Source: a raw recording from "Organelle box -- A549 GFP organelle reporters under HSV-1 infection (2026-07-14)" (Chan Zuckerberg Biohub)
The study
Live A549 human lung adenocarcinoma cells, each well carrying one GFP-tagged organelle marker, are left uninfected or given mCherry-tagged herpes simplex virus 1 (HSV-1) at MOI 3 and imaged by spinning-disk confocal every 3 h.

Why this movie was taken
It is one field of many in a survey of organelle reporters with and without virus; nobody chose it for what it shows. This marker has 32 infected fields (wells C5, D5) and 18 uninfected control fields (A5, B5). Four panels show the same field. Top left: GFP-tagged PNPLA2, a marker for lipid droplets, as the archive's maximum projection, which may not span the cells' whole depth. Top right: label-free phase, one plane. Bottom left: the virus's mCherry, which reports infected cells by filling them, one plane. Bottom right: Hoechst (DNA), one plane. There are only 6 frames, at 0, 3, 6, 9, 12 and 15 h after virus was added; cells can move, divide or detach unseen between them. Scale 0.351 µm per pixel. Fluorescence is shown at fixed contrast with gamma 0.7, and the brightest parts can saturate. Bleaching, drift and focus are not corrected.

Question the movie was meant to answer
Do the PNPLA2 signal, cell shape, nuclear DNA stain and viral mCherry change over 15 h after HSV-1 is added, and if so, when and in which cells?

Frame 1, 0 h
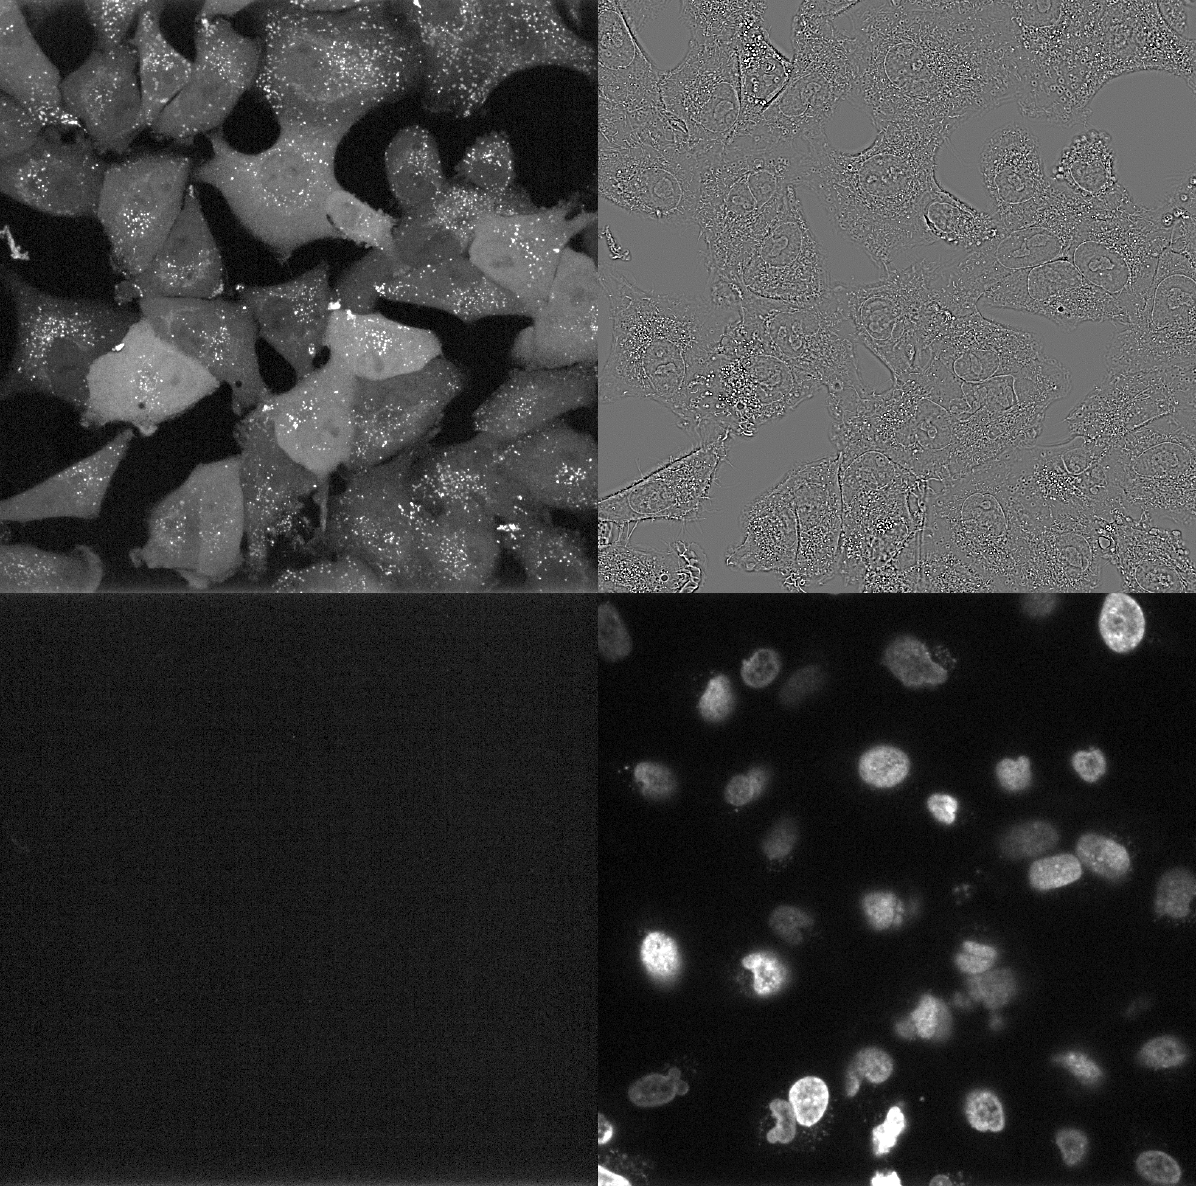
These A549 cells, an alveolar-type lung carcinoma line, store fatty acids as triglyceride in lipid droplets. PNPLA2 (ATGL) docks on droplets and cuts the first fatty acid from triglyceride, supplying fuel and membrane precursors. It also has a cytosolic pool, so the GFP reports where the lipase sits rather than how much lipid there is or how active the enzyme is. The experiment asks what happens when HSV-1 enters. From other work, its capsids deliver DNA through nuclear pores, viral genes switch on in waves, and replication compartments reorganise host chromatin before cells round up. At MOI 3, about 95% of cells should receive an infectious dose.

At 0 h the cells look essentially uninfected: no cell has detectable mCherry, as expected before viral genes are expressed. Most are spread and attached in a patchy, subconfluent sheet, with a few more compact. PNPLA2 marks many small puncta, often clustered beside the nucleus, over a diffuse pool that varies severalfold between cells, probably from unequal reporter expression. In the brightest cells that pool may mask some droplets. Several nuclei are already lobed or blebbed, with small DNA-stained bodies nearby, perhaps micronuclei or fragments. These irregularities precede any visible infection, so later nuclear distortion alone cannot be blamed on the virus.

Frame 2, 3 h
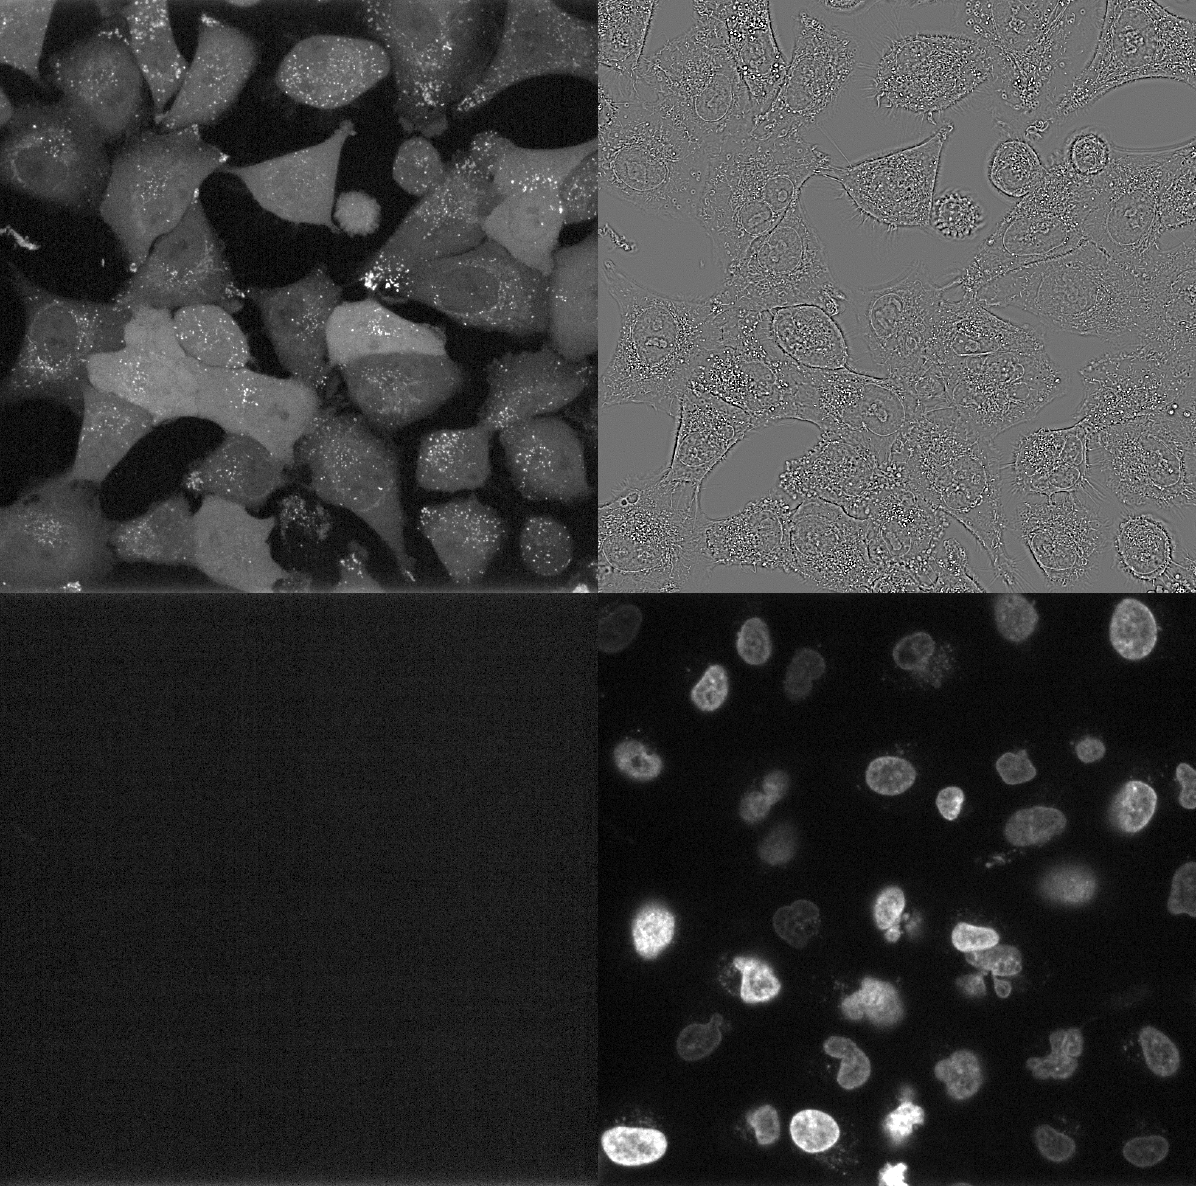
Virus-driven reporter is still undetectable in every cell at 3 h. From other work, HSV-1 immediate-early and early genes can already be active by now, with viral DNA replication just beginning, so a dark cell is not necessarily uninfected.

Cells have meanwhile begun to pull in their edges, and the sheet's cover drops from about 72% to 65% of the field. The large spread cell near the top is now a compact oval fringed by fine retraction fibres, its neighbour below has become a smooth triangle, and a small cell beside that one is round and knobbly. None of the three has condensed chromosomes, so mitotic rounding is unlikely. Two other infected fields lost 11–16% of their cover in this interval, whereas three uninfected fields changed by between −5% and +17%. Exposure to virus is therefore the probable cause, though motility or unequal handling of wells could contribute.

PNPLA2 puncta hold a smaller share of the signal, as in the triangular cell, perhaps because lipase left droplets or droplets shrank. One uninfected field fell almost as much, so this is not clearly viral. Nuclear rims and lobes look crisper, but equally well-focused uninfected nuclei look similar, so they are not yet evidence of viral chromatin remodelling.

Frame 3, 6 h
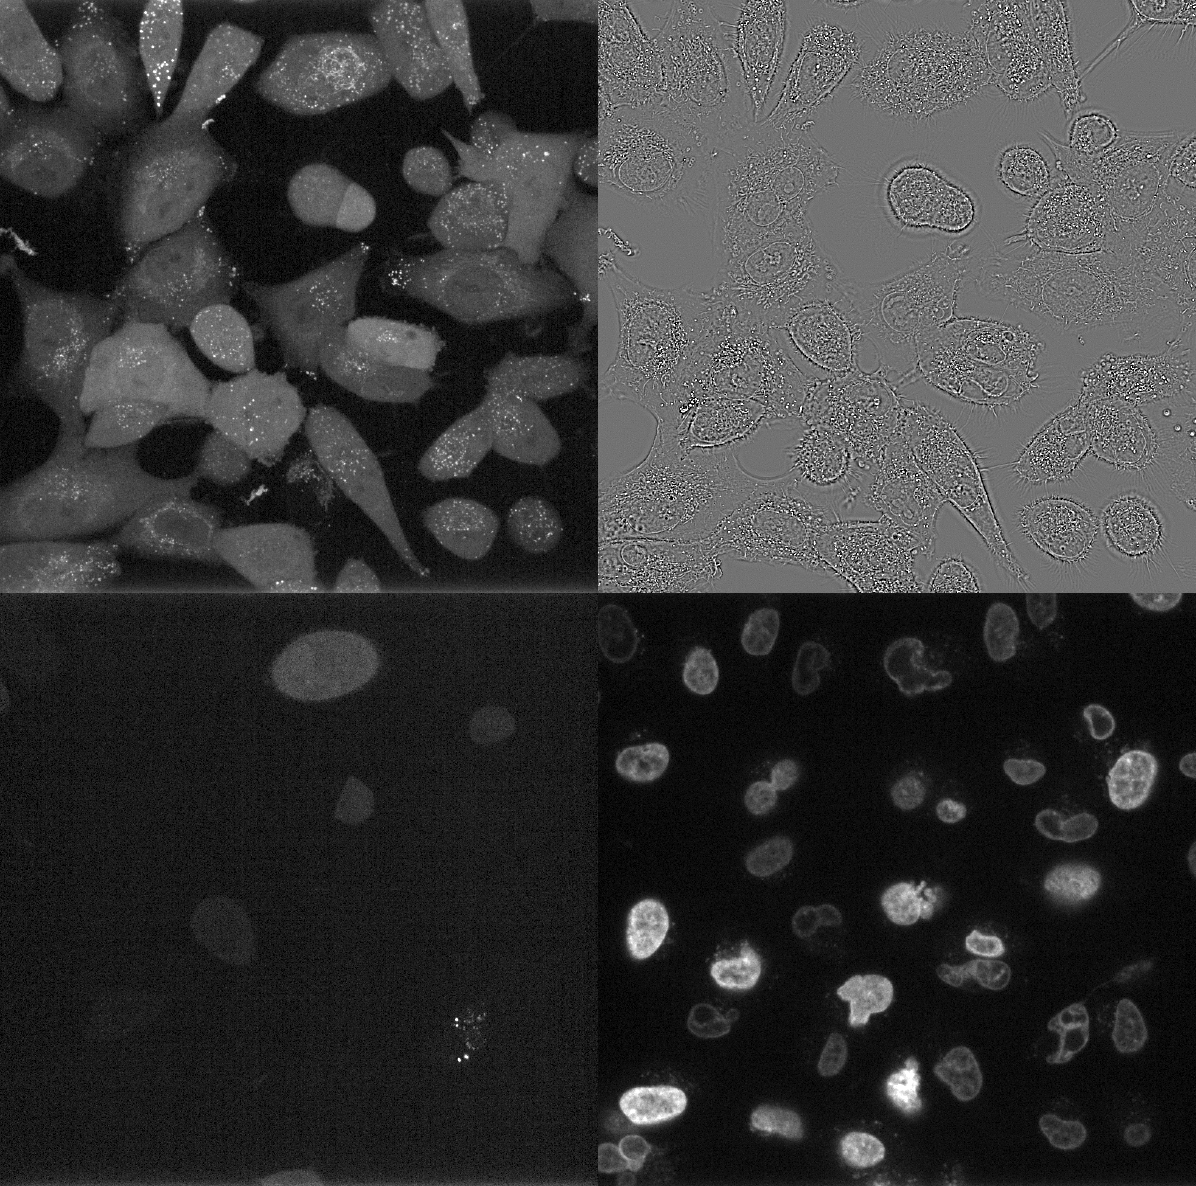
HSV-1 gene expression has become visible between 3 and 6 h: mCherry now fills a minority of cells. The large oval cell near the top is brightest; dimmer signal fills the small round cell to its right, the small cell capping the former triangle, an oval cell in the central cluster and a cell cut by the lower edge. One lower-right cell instead shows bright specks in and around a nucleus whose DNA stain is split into hollow chambers, so the specks are probably viral protein.

The virus is probably also taking over nuclei. In that cell, three of the filled ones (not the cap) and a fainter one at lower left, DNA stain outlines the rim around a dim interior, consistent with replication compartments pushing host chromatin aside, which in Vero cells begins around 4 h (PMC6832731). Six nuclei are now less than half as bright inside as at the rim, a state absent from three uninfected fields. At least two such nuclei lie in mCherry-dark cells, so chromatin change can precede detectable reporter.

The triangular cell rounded without mCherry, so rounding alone does not show reporter expression; the sheet as a whole is still retracting, unlike uninfected fields. PNPLA2 responds inconsistently: puncta gather beside the nucleus in the brightest infected cell, but are sparse in some others.

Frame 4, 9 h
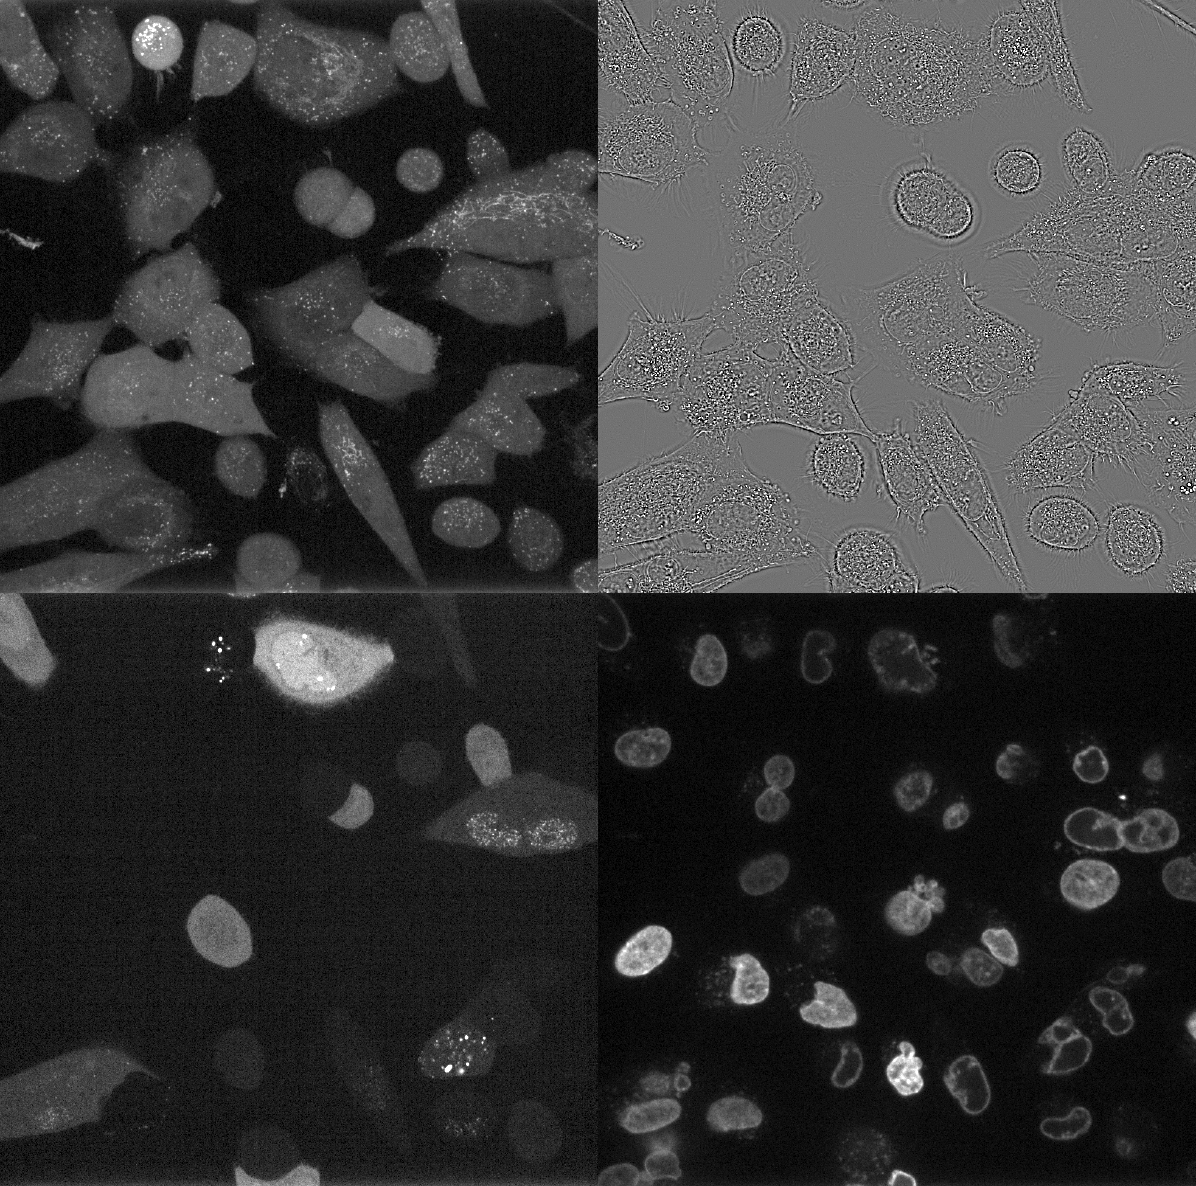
Viral gene expression is rising steeply and asynchronously. mCherry is far brighter in the large cell near the top, the cap cell and the central oval cell, while others at the edges and lower part of the field are only now becoming detectable. Onset differences of more than 3 h are known for HSV-1 (PMC5671993).

In several cells the viral reporter also gathers into dots over or around nuclei. If it is attached to a viral protein, these could be replication or capsid-assembly sites. The lower-right speck cell is now filling with mCherry, so nuclear dots came before filling there.

Two neighbours near the right edge have probably fused. At 6 h they were a dim rounded cell and a brighter spread cell, their nuclei about 30 µm apart; now one continuous cell filled with mCherry contains two touching nuclei, both packed with granules and one largely emptied. Close overlap is a less likely alternative. HSV-1 glycoproteins can fuse cells. PNPLA2 forms streaks in that cell and in the brightest one, perhaps along cytoskeleton or ER membranes.

The former triangle, rounded while dark at 6 h, is now faintly mCherry-positive, so its shape change came before its reporter. An mCherry-dark spindle cell near the top has rounded, while the brightest cell has re-spread; shape and reporter level do not march together.

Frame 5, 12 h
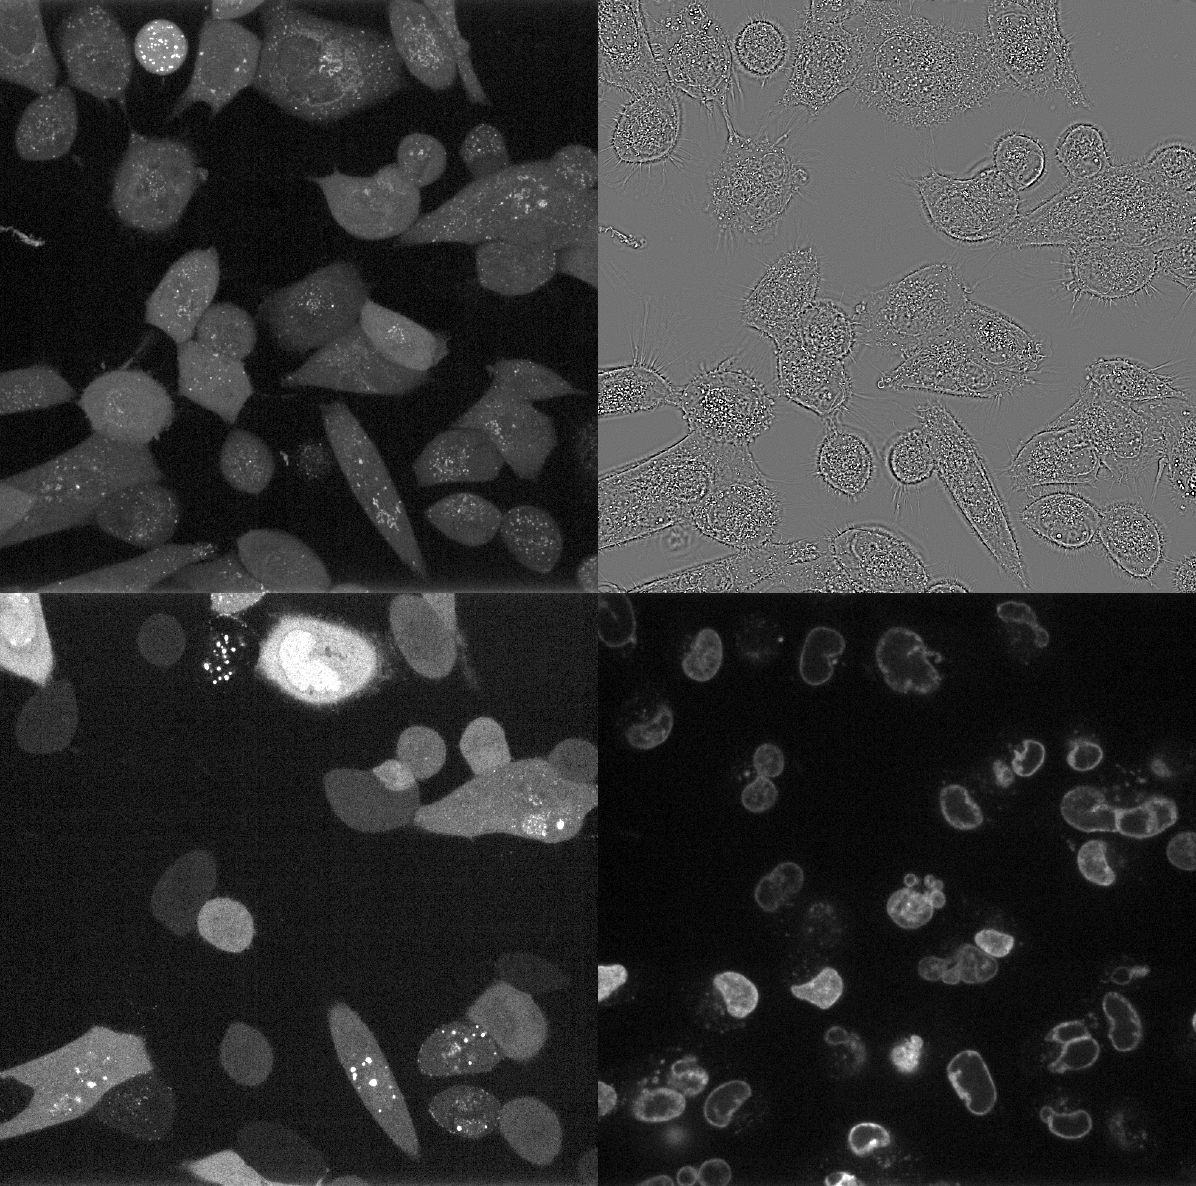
HSV-1 reporter expression has reached most cells by 12 h, with steep rises in the lower spindle cell, the lower-left cell and several near the right edge. Two newly mCherry-positive cells, the compacting one at upper left and the upper one in the left cluster, had textured nuclei at 9 h and now have indented or rim-stained ones, so chromatin displacement and reporter rise within the same interval.

The brightest cell's nucleus is now nearly filled with mCherry and has little DNA stain inside, probably because replication compartments rich in viral protein occupy most of it. Its signal reaches the display limit, so the earlier dots may have merged or may only be masked. The lower spindle cell gained large dots over its emptied nucleus. The cell left of the brightest one has dots but almost no cytoplasmic signal, so nuclear accumulation does not require filling.

In the paired-nucleus cell PNPLA2's diffuse signal is now nearly even from end to end, which strengthens the case for fusion. It lost most granules over one nucleus, while its PNPLA2 streaks became short clumps; that arrangement was transient. One mCherry-dark cell in the left cluster also rounded, and its nucleus is notched. The central trio stays dark with textured nuclei, perhaps infected late or not at all.

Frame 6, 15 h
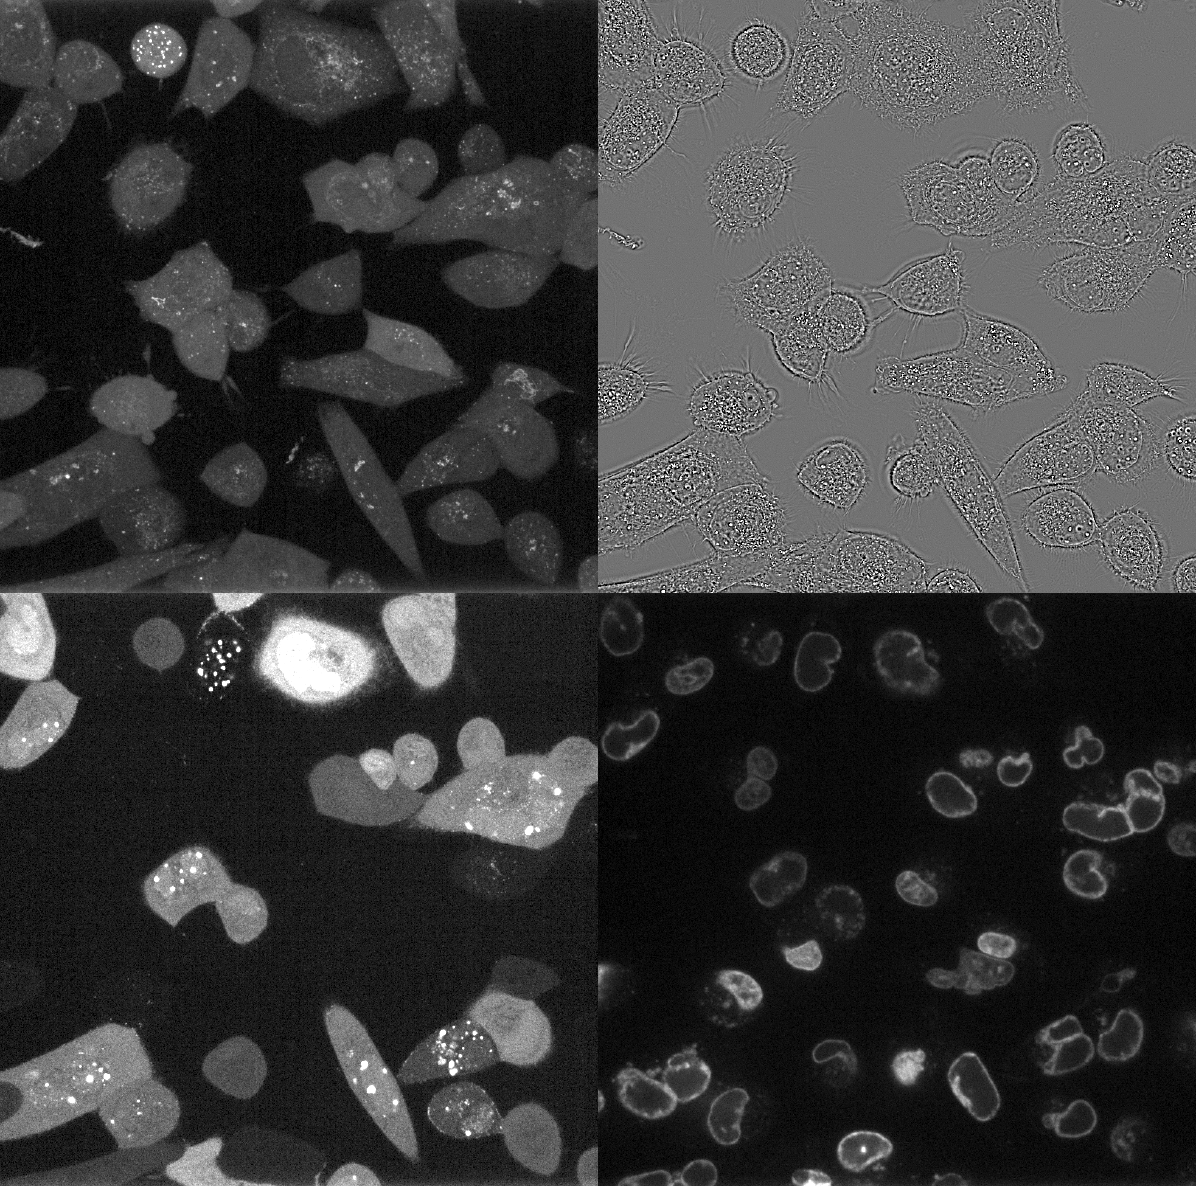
HSV-1 continues to remodel nuclei, with late cells repeating the sequence seen earlier. Two cells that were faint and undotted at 12 h, at upper left and in the left cluster, now fill with mCherry and carry several large dots over hollowed nuclei. This dim-to-dotted step within 3 h suggests viral protein accumulating in replication or assembly compartments. In the paired-nucleus cell, dots now sit over both nuclei, and the nucleus still textured at 12 h has emptied. Nearly every clearly hollowed nucleus now lies in an mCherry-positive cell.

The cell beneath it had displaced chromatin at 12 h but shows only faint mCherry now, and the left-cluster cell that rounded while dark is only just detectable, so nuclear takeover and rounding can both precede visible reporter. The dotted cell beside the brightest one still lacks cytoplasmic filling, so its dots are not simply a brief prelude to it.

Infection is not uniform: the central trio stays dark, though its upper member retracted. PNPLA2 clumps mostly faded in the infected spindle cell but persist in others, so no common droplet response emerges. The sheet's cover has levelled off at about 43% of the field, and most infected cells remain attached, with no obvious lysis.

